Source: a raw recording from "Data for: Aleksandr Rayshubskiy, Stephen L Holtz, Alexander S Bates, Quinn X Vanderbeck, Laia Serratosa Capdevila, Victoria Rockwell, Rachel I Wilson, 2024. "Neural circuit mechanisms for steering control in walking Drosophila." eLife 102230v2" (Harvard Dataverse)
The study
The paper concerns neural circuits for steering in walking flies. This deposit holds 177 two-photon trials of the central complex, from four experimental and four control flies. File labels suggest GCaMP6f in E-PG compass neurons and the ATP-gated channel P2X2 in P-EN1 neurons; controls lack the P-EN1 driver. All of this is inferred.

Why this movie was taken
It is one trial of that collection, apparently made to test how puffs meant to activate P-EN1 neurons affect E-PG activity. It was not chosen for its content and may be uneventful. Top: green is channel 1 (inferred GCaMP6f), magenta is the red detector (source unknown). Bottom: green dF/F of the same field, black-red-yellow-white for 0 to 3.6, relative to each pixel's 20th percentile. Inferred puffs: 3.5, 12.5, 25.3, 35.6 and 47.1 s; substance (presumably ATP), dose and site are not recorded. 250 frames, 0.2421 s each, cover 60.5 s. Each averages 3 volumes of 16 planes, so depths overlap. Smoothed, no motion correction: brain movement can change dF/F. Neuropil, orientation and scale are unknown; walking is not shown.

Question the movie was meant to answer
Does the calcium signal change in level or position over the trial, and do any changes bear a consistent relation to the puff times?

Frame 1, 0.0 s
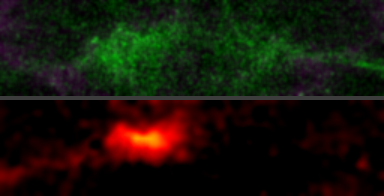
The cells reporting here are probably E-PG compass neurons, whose GCaMP6f signal rises with intracellular calcium and so follows their spiking and synaptic input with a lag. In other work, E-PG dendrites tile the ellipsoid body, and their axons reach the protocerebral bridge and gall. Local excitation and broad inhibition hold activity in one "bump" that encodes heading. P-EN1 neurons receive E-PG input in the bridge and return it to the ellipsoid body shifted by about one wedge; when turning makes the left and right populations unequal, the bump rotates. The experiment apparently asks whether opening P2X2 cation channels in P-EN1 cells with ATP can push the bump to a new position.

Before the first inferred puff, the compass population already holds a single localized bump: calcium is well above baseline, by very roughly 2 dF/F at its core, in one half of the neuropil, while the other half stays near baseline despite visible resting GCaMP fluorescence. That contrast argues for selective activity rather than missing indicator. One bump would fit the ellipsoid body, though I can't exclude part of the bridge, where E-PG activity normally appears on both sides. One frame can't show whether this bump is stable or moving.

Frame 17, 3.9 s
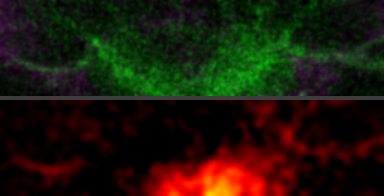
The compass population weakens its bump and slides the remains toward the lower midline before the first inferred puff, then builds a strong bump there just after it. E-PG calcium first intensified in the original half, peaking near 1.2 s above 3 dF/F, then fell steeply by 1.9 s. From 2.2 to 2.9 s activity of about 1 dF/F ran along the lower margin of that half to the lower midline, and at 3.2-3.6 s it was diffuse and below 1. The loss of amplitude therefore can't be a response to the 3.5 s puff.

By 3.9 s strong activity spans the lower midline and reaches into the opposite half, while the original site is near baseline. The steep rise follows the puff within about 0.4 s, as P-EN1 drive recruiting these E-PG cells would predict. But the weak bump was already heading for the lower midline, so a turn could have brought it there and the puff may mainly have amplified it. The bump is cut off by the field's edge, and a depth shift could exaggerate its fading and return. The U-shaped neuropil with lateral processes modestly favours the ellipsoid body.

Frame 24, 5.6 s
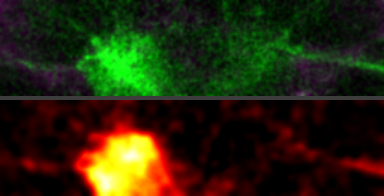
The compass population carries its bump back across the lower midline and re-forms it in the half where it began. E-PG calcium first strengthens opposite the original site, peaking around 4.4 s, then spans both sides of the midline as two weaker peaks at 4.9-5.1 s. By 5.3 s it is centered in the original half, and at 5.6 s it is compact and intense there while the other half is near baseline. These intermediate positions favor rotation through neighboring wedges over a jump, although GCaMP6f decay could make successive wedges look active together.

Competition through broad inhibition probably silences the abandoned side. P-EN1 activation at 3.5 s could have displaced the bump temporarily, after which heading inputs restored it; a turn and counter-turn fit equally well. The process lateral to the abandoned half switches at 5.6 s from an active upper branch to an active lower branch, so different E-PG neurites probably light up with the two bump positions. Sideways tissue shift is only a few percent of the bump's width and can't produce this reversal, though a depth shift may still affect brightness.

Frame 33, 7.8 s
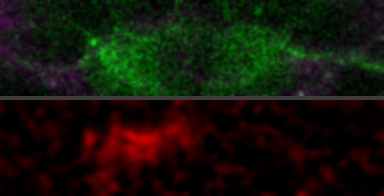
The compass population holds its bump in the original half, then lets it fade in place. E-PG calcium climbs further to about 5.8-6.3 s, exceeding 3.6 dF/F in its core, then declines stepwise from 6.8 s to roughly 1 dF/F at 7.8 s. The opposite half stays near baseline, so activity is not visibly handed to a neighboring site. Weak activity remains along the bump's upper side, leaning toward the midline; this could be a residue or an early shift.

E-PG firing has probably dropped, with GCaMP6f decay smoothing the fall. In other work, bump amplitude often falls when a fly slows or stops, but walking isn't shown here. Both halves still show similar resting fluorescence, so a complete loss of focus is unlikely. A process leaving the opposite side fades too, perhaps an active E-PG neurite, though movement could mimic this.

No puff occurs here, so as at 1.9 s, bump strength can collapse without one, weakening any causal reading of changes after 3.5 s.

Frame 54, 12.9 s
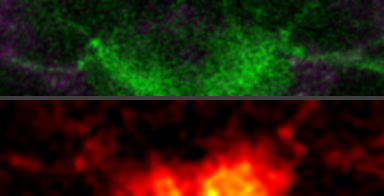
The compass population re-formed a strong bump in the original half before the second inferred puff, then shifted it across the lower midline as that puff arrived. A weak bump of about 1 dF/F first appeared opposite at 9.5-10.2 s, before activity returned by 11.2 s and strengthened by about 12 s. It weakened around the puff, and within about 0.4 s of it the lower wedges rose steeply. At 12.9 s the main peak lies opposite, a smaller one remains near the midline, and most of the original site is near baseline.

This resembles the pattern at 3.9 s, a repeat that would fit P-EN1 input recruiting E-PG cells at a preferred position. The unprompted crossing at 9.5 s is a poor match: it was much weaker and centered higher in that half. Two matches remain suggestive. The original site's fast fall fits reduced firing, probably with broad inhibition, limited by GCaMP6f decay.

The lower branch of the opposite-side process brightened alongside the original-half bump at 12.1 s and faded after it left, while the upper branch rose with the new bump. Each branch probably carries E-PG neurites from different wedges.

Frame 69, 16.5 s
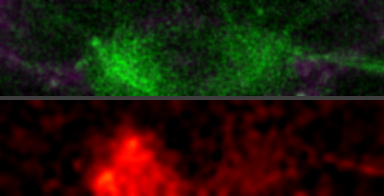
The compass population intensifies its bump opposite the original site about 1 s after the second inferred puff, lets it weaken and climb away from the lower midline, then re-forms one in the original half. E-PG calcium exceeds 3.6 dF/F at 13.6 s and fades steadily; from 14.8 to 16.2 s about 1 dF/F persists higher in the opposite half. By 16.5 s the original half is active again.

The opposite-side peak came about 0.9 s after the first puff, so the timing repeats, fitting P-EN1 drive. Re-formation in the original half follows at roughly 1.8 and 4 s, so it looks less puff-locked and may reflect heading input or turning. Unlike the earlier return, no lower-midline activity bridges the switch, suggesting a jump, though unseen wedges or a brief transit remain possible. The tissue shifts slightly sideways near 15 s without any strong bump, so such movement doesn't make the signal.

The original-side process is active with the lower-midline bump at 13.6 s and dims with it. So do the knot beside that bump and the upper branch of the opposite process, so the pairing isn't simply crossed.

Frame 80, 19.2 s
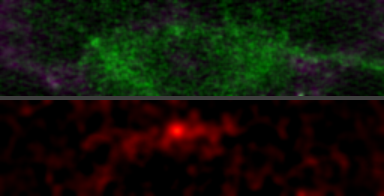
The compass population builds the original-half bump to a peak, then loses most of it while weaker activity moves onto the neuropil's upper arc. E-PG calcium reaches about 3.3 dF/F at 17.5 s, halves within about 0.3 s, partly recovers by 18.5 s and falls again. By 18.7 s the remaining core sits higher and nearer the midline, beside a separate focus on the arc. At 19.2 s that focus, only about 1 dF/F, dominates a faint band reaching toward the opposite half.

This looks like a weakening bump rotating through upper wedges, whereas earlier bridged crossings used the lower midline. Resting fluorescence now shows an arch joining the halves, so "U-shaped" was probably incomplete; activity on both routes strengthens the ellipsoid-body reading. The focus lies on a small bright point of the arc, so it may be one neurite or varicosity rather than the bump's center, but the band around it is active too.

The lower branch of the opposite-side process stays active with this bump and fades with it, supporting a crossed pairing for that branch. The last puff was over 4 s before this interval, so turning or a drop in drive seems likelier than direct P-EN1 activation.

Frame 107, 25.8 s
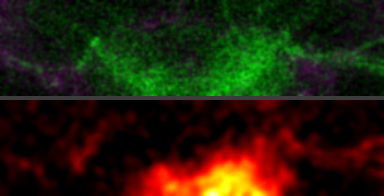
The compass population stays weakly active for about five seconds, then builds a strong bump just after the third inferred puff. E-PG calcium is diffuse at 20.4 and 21.4 s, with a brief focus of about 1.3 dF/F between them in the half away from the long, branching lateral process. A fainter bump occupies the branching-process half at 22.4 s, the other half at 23.6-24.3 s, and the branching half again by 24.8 s. Heading coding probably persists at low gain, as in quiet flies in other work.

By 25.8 s E-PG calcium exceeds 3 dF/F across the lower midline, strongest toward the branching-process side, while the upper arc stays near baseline. The weak bump before the puff lay higher in that half, and the lower wedges stayed below about 0.6 dF/F on average until after it, then roughly tripled within one sample. These lower wedges were also engaged around both earlier puffs, so this third match, after a quiet stretch, strengthens the case for P-EN1 drive. The upper branch of the lateral process lights up with the bump, probably as active E-PG neurites, and sideways tissue shift is far too small to explain so large a local rise.

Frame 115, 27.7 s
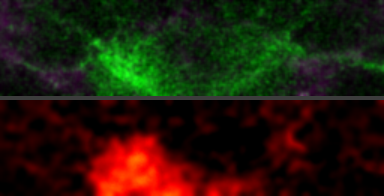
The compass population drives its lower-midline bump to a peak about a second after the third inferred puff, lets it decay, then carries activity across the lower midline into the half away from the branching process. E-PG calcium exceeds 3.6 dF/F by 26.0 s and is broadest at 26.5 s, a delay close to those of the first two post-puff peaks (about 0.9 and 1.1 s). That repeat favors P-EN1 drive.

The bump fades stepwise from 26.7 s, and by 27.5 s a weaker band of roughly 1-1.5 dF/F lies along the lower margin, centered on the midline. By 27.7 s the new bump approaches 2 dF/F, with a tail still along the lower midline. Probably the puff's drive faded and heading input or competing wedges took over. The band makes a fast rotation likely, as after the first puff, though the change within about 0.24 s also fits re-formation.

The knot beside the branching process and that process's upper branch brighten and fade with or slightly after the nearby bump, probably as active E-PG neurites, which complicates purely crossed pairing.

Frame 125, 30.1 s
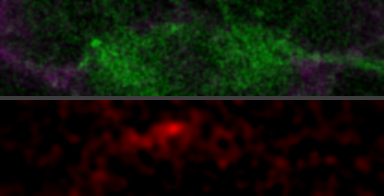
The compass population weakens the bump it had just re-formed, then carries what remains up from the lower wedges onto the upper arc. E-PG calcium falls from about 2 dF/F and by 28.4 s is split weakly across both lower halves. By 28.9 s it has partly recovered in the half away from the branching process. It then moves upward at 29.4 s and reaches the arc at 29.6 s, where a small focus of about 1 dF/F near the midline is the main activity left at 30.1 s.

These overlapping positions suggest rotation through neighboring wedges at falling amplitude, and they repeat the route at 18.7-19.2 s. The arc focus appears at exactly the same small bright point as then, so it may be a fixed neurite or varicosity; the fainter band beside it is the better sign of active upper wedges. The lower branch of the process across the midline stays active through 28.9 s and then dims, again fitting crossed pairing for that branch.

No puff falls in this interval, and the last was 2.4-4.8 s earlier, so turning or falling network drive seems likelier than direct P-EN1 activation.

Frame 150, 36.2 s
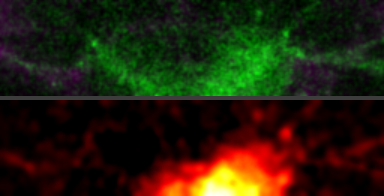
The compass population drifts at low amplitude for about five seconds, then builds a strong lower-midline bump within about 0.6 s of the fourth inferred puff. E-PG calcium first crosses the upper arc toward the branching-process half (31.1 s), completing the earlier arc route. It then sits weakly in the other half at 32.1-33.0 s, is barely focused on the branching side at 34.3 s and is faint opposite at 35.2 s, as expected of a network with low drive.

At 36.2 s it is near 3.6 dF/F, mainly toward the branching-process side. This is the cleanest match yet: the wedges there were near baseline right up to the puff, and the faint activity was in the other half. Four recurrences fit P-EN1 input recruiting the same E-PG cells from different starting positions, with inhibition probably silencing the rest.

The upper branch of the lateral process lights up as the bump forms. The tissue barely shifts sideways here, so movement in the plane can't explain the rise, though a depth shift isn't excluded. A sensory response to the puff remains possible on this trial alone.

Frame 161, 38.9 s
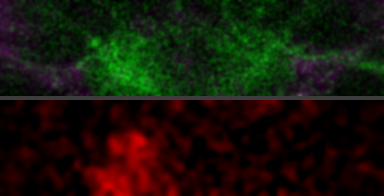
The compass population drives its lower-midline bump to a peak about 1 s after the fourth inferred puff, then moves the weakening bump up into the branching-process half before activity switches sides. E-PG calcium exceeds 3.6 dF/F over its widest area at 36.7 s and falls over the next second, steeply from about 37.2 s. Roughly 1 dF/F then persists through 38.4 s, centered higher in that half. By 38.9 s this site is near baseline and a bump of similar strength occupies the other half.

The peak delay resembles the earlier ones, strengthening the case for transient P-EN1 drive. Probably recurrent excitation holds the remaining bump until heading input or competition moves it, much as after the second puff. Activity has re-formed in this same half after all four puffs, but at about 1.8, 4, 2.4 and 3.3 s. Because this half is also active so often without puffs, the return says little about them. No bridge is visible, but sampling could miss a fast rotation.

The knot and the upper branch of the process brighten with the same-side bump at 36.7 s, whereas the lower branch has followed the bump across the midline, so the two branches probably belong to different wedges.

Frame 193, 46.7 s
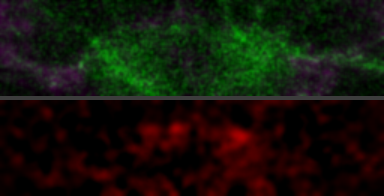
The compass population carries a mostly weak bump back and forth between the halves, mainly over the upper arc, with no puff to drive it. E-PG calcium leaves the lower wedges and lies at about 1 dF/F or less along the arc and upper branching side from 39.4 to 40.4 s. It returns to the half away from the branching process at 40.6 s, peaks near 1.8 dF/F at about 41 s, and holds at 1-1.6 dF/F, drifting upward, until 43.4 s. By 44.0 s only a small focus remains on the arc near the midline. About 1.2 dF/F then occupies the branching half at 44.5-45.4 s, and the bump is back on the other side at 45.7-45.9 s.

The arc positions between the first two switches suggest rotation through upper wedges, probably from turning or drifting heading input. The last switch shows both halves weakly active together, so it looks more like competition between two sites. The lower branch of the lateral process is active with the opposite-half bump at 42.8 s, again fitting crossed pairing for that branch.

At 46.7 s, 0.4 s before the fifth puff, weak activity is split along the arc and upper branching side. The lower midline is near baseline, so strong activity there after the puff would be another clear recurrence.

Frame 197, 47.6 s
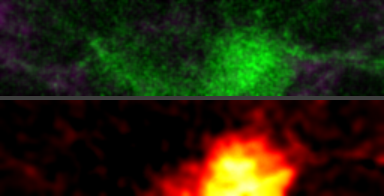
The compass population gathers its weak, split activity into one strong bump in the branching-process half within about 0.5 s of the fifth inferred puff. E-PG calcium is still near 1 dF/F or less on both sides at 47.1 s. It then rises on the branching side to about 1.5 at 47.4 s and roughly 3 at 47.6 s, spreading down to the lower wedges and, more weakly, to the lower midline. The other half and the arc between them fall to near baseline, and resting fluorescence there also dims, as broad inhibition would predict.

A fifth rapid rise near the puff strengthens the case for P-EN1 drive, and little activity precedes it. It is only a partial match in position, however: the bump lies mainly in the branching half, where weak activity already sat. P-EN1 input may therefore have amplified an existing focus more than moved it. The outline changes only modestly, so movement alone is an unlikely cause, but a sensory response or a turn remains possible.

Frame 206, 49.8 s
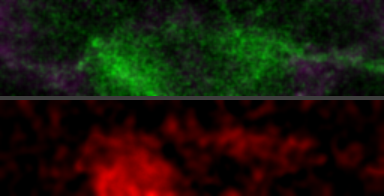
The compass population carries its fifth post-puff bump down into the lower wedges, peaks, and then switches sides. E-PG calcium exceeds 3.6 dF/F over its widest area at 48.4 s, about 1.1-1.3 s after the puff, close to the earlier delays of roughly 0.9-1.1 s. The core has slid low on the branching-process side and reaches toward the midline, so this bump converges on the place engaged after the earlier puffs, from a higher start.

By 49.1 s the core has collapsed into two parts: a peak of about 2 dF/F across the lower midline and a weaker residue on the branching side. The midline peak dies out, while the residue climbs to the upper branching side at about 1 dF/F by 49.8 s. There a bump of similar strength has just appeared in the other half. Activity has returned there after every puff, here at 2.7 s. Probably transient P-EN1 drive fades, and two remnants compete until heading input or inhibition settles the position.

The knots, the upper branch of the lateral process and the process on the other side all brighten with this bump, so neurite pairing is not purely crossed.

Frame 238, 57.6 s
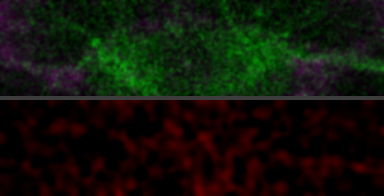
The compass population strengthens its re-formed bump briefly, then rotates a weakening bump over the upper arc and back before losing clear focus, with no puff in the interval. E-PG calcium peaks at about 2.4 dF/F at 50.1 s, low in the half away from the branching process, then dips and holds 1.2-1.4 dF/F higher in that half at 51.0-51.3 s. Over successive samples at 52.2-53.2 s it moves over the arc into the upper branching half, reaching about 1.5 dF/F. It weakens there, crosses back over the arc at 54.7-54.9 s to about 1.6 dF/F at 55.4 s, and shrinks to an arc focus near the midline at 56.4 s. These neighboring positions support rotation through upper wedges in both directions, as turning or drifting heading input would produce.

By 57.6 s only diffuse, noise-level activity remains while both halves keep similar resting fluorescence, so E-PG drive has probably fallen, perhaps because the fly is quiet.

No strong lower-midline bump forms here, in contrast to the roughly one-second peaks after all five puffs. That favors puff-linked recruitment, but strong bumps elsewhere at 6 and 17.5 s show that amplitude alone isn't diagnostic.

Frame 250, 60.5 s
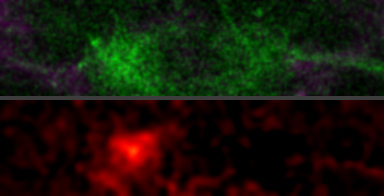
The compass population comes out of its quiet spell with weak, unsettled activity and shows a focused bump in the last frame, more than 13 s after the last inferred puff. E-PG calcium first returns diffusely at 58.1 s. By 59.0 s it is split into two weak patches, about 1 dF/F or less, in opposite halves. The patch toward the branching process then fades, the other fluctuates through 59.8 s and thins to a weak arc at 60.3 s, and at 60.5 s a compact bump of roughly 1.6 dF/F fills that half while its rival is near baseline. This could be competition resolved by local excitation and broad inhibition as drive or heading input returned. One frame can't show whether the bump would last.

Over the trial, bumps form, move and fade without puffs, but strong lower-midline activity peaked about 0.8-1.3 s after all five. The lower wedges on the branching side averaged 2.7-3.4 dF/F at those peaks and stayed below 0.7 outside the three seconds after puffs. The later return to the other half recurs here unprompted, so it is probably not a puff effect. Two trials from control flies lacking the P-EN1 driver show no such site-locked rise, which favors P-EN1 cells as the cause.

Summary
The E-PG compass neurons probably form a ring-attractor network, in which local excitation and broad inhibition hold calcium activity in one heading bump, and P-EN1 input can shift it. The arch-and-trough shape of the neuropil favours the ellipsoid body, cut off below.

A bump occupied one half at 0 s, weakened steeply by 1.9 s and slid faintly toward the lower midline, all before any puff. Strong activity in the lower midline and the branching-process half then peaked near 4.4, 13.6, 26.0-26.5, 36.7 and 48.4 s, after the five inferred puffs. Each peak decayed within about a second, and within about 1.8-4 s of the puff a bump re-formed in the other half, sometimes by visible travel across the lower midline (5.3, 27.5 s).

Between these episodes the network was also active by itself. Strong bumps appeared near 6 and 17.5 s, and weak ones moved between halves, often over the upper arc (18.7-19.2, 29.4-31.1, 39-45, 52-55 s). Focus almost vanished at 57.6 s. A compact bump appeared unprompted in the last frame, too late to show whether it lasted.

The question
The movie answers this well for timing and place, less well for cause. E-PG calcium clearly changes in level and position. After all five puffs the same lower wedges rise steeply within about 0.4 s and peak at roughly 0.7-1.3 s. Averaged over those wedges, dF/F reaches 2.7-3.4 after each puff and stays below 0.7 outside the three seconds after puffs. The fourth is cleanest, because those wedges were at baseline right up to the puff; the fifth rises from weak, split activity. The first is less clean, since a weak bump was already drifting that way. The third rise follows its puff rather than preceding it.

Bumps also strengthen, cross and fade without puffs (1.9, 9.5, 41 s), so neither amplitude nor movement alone marks a response. The return to the other half is no evidence either, since activity appears there after most randomly chosen times too.

Sideways tissue shifts are only a few percent of a bump's width and also occur without strong bumps, so they can't explain the peaks; depth shifts aren't excluded. In two trials from control flies without the P-EN1 driver, 23 puffs gave no repeatable rise at one site, though one of those trials had little signal. Another P-EN1 fly showed a repeated rise at one site after its three puffs. This favours P-EN1 drive over a sensory response, but walking data are needed to rule out turns.

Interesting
1. The post-puff bump lands in similar wedges from different starting positions (12.9, 36.2, 48.4 s). This suggests place-specific drive, perhaps from one group of P-EN1 cells, rather than a fixed rotation. Confidence is fairly high for the place, moderate for the cells. Moving the pipette along the protocerebral bridge should move the target wedges.

2. Bump amplitude falls nearly to noise (20.4, 21.4, 57.6 s), with only brief focus between. Network gain may drop when the fly is quiet while the heading memory is lost or stored elsewhere. I'm fairly sure of the drop, not its cause. Comparing bump position before and after pauses with walking and a visual landmark would test this.

3. The lateral process has two branches that follow different bump positions. Its lower branch brightens with the bump across the midline (12.1, 17.5, 28.9 s), its upper branch and knot with the same-side bump after each puff; the opposite process follows the lower midline. They are probably E-PG neurites from particular wedges. Confidence is moderate, because depths overlap. Depth-resolved imaging with single-cell labelling could map each branch to its wedge.

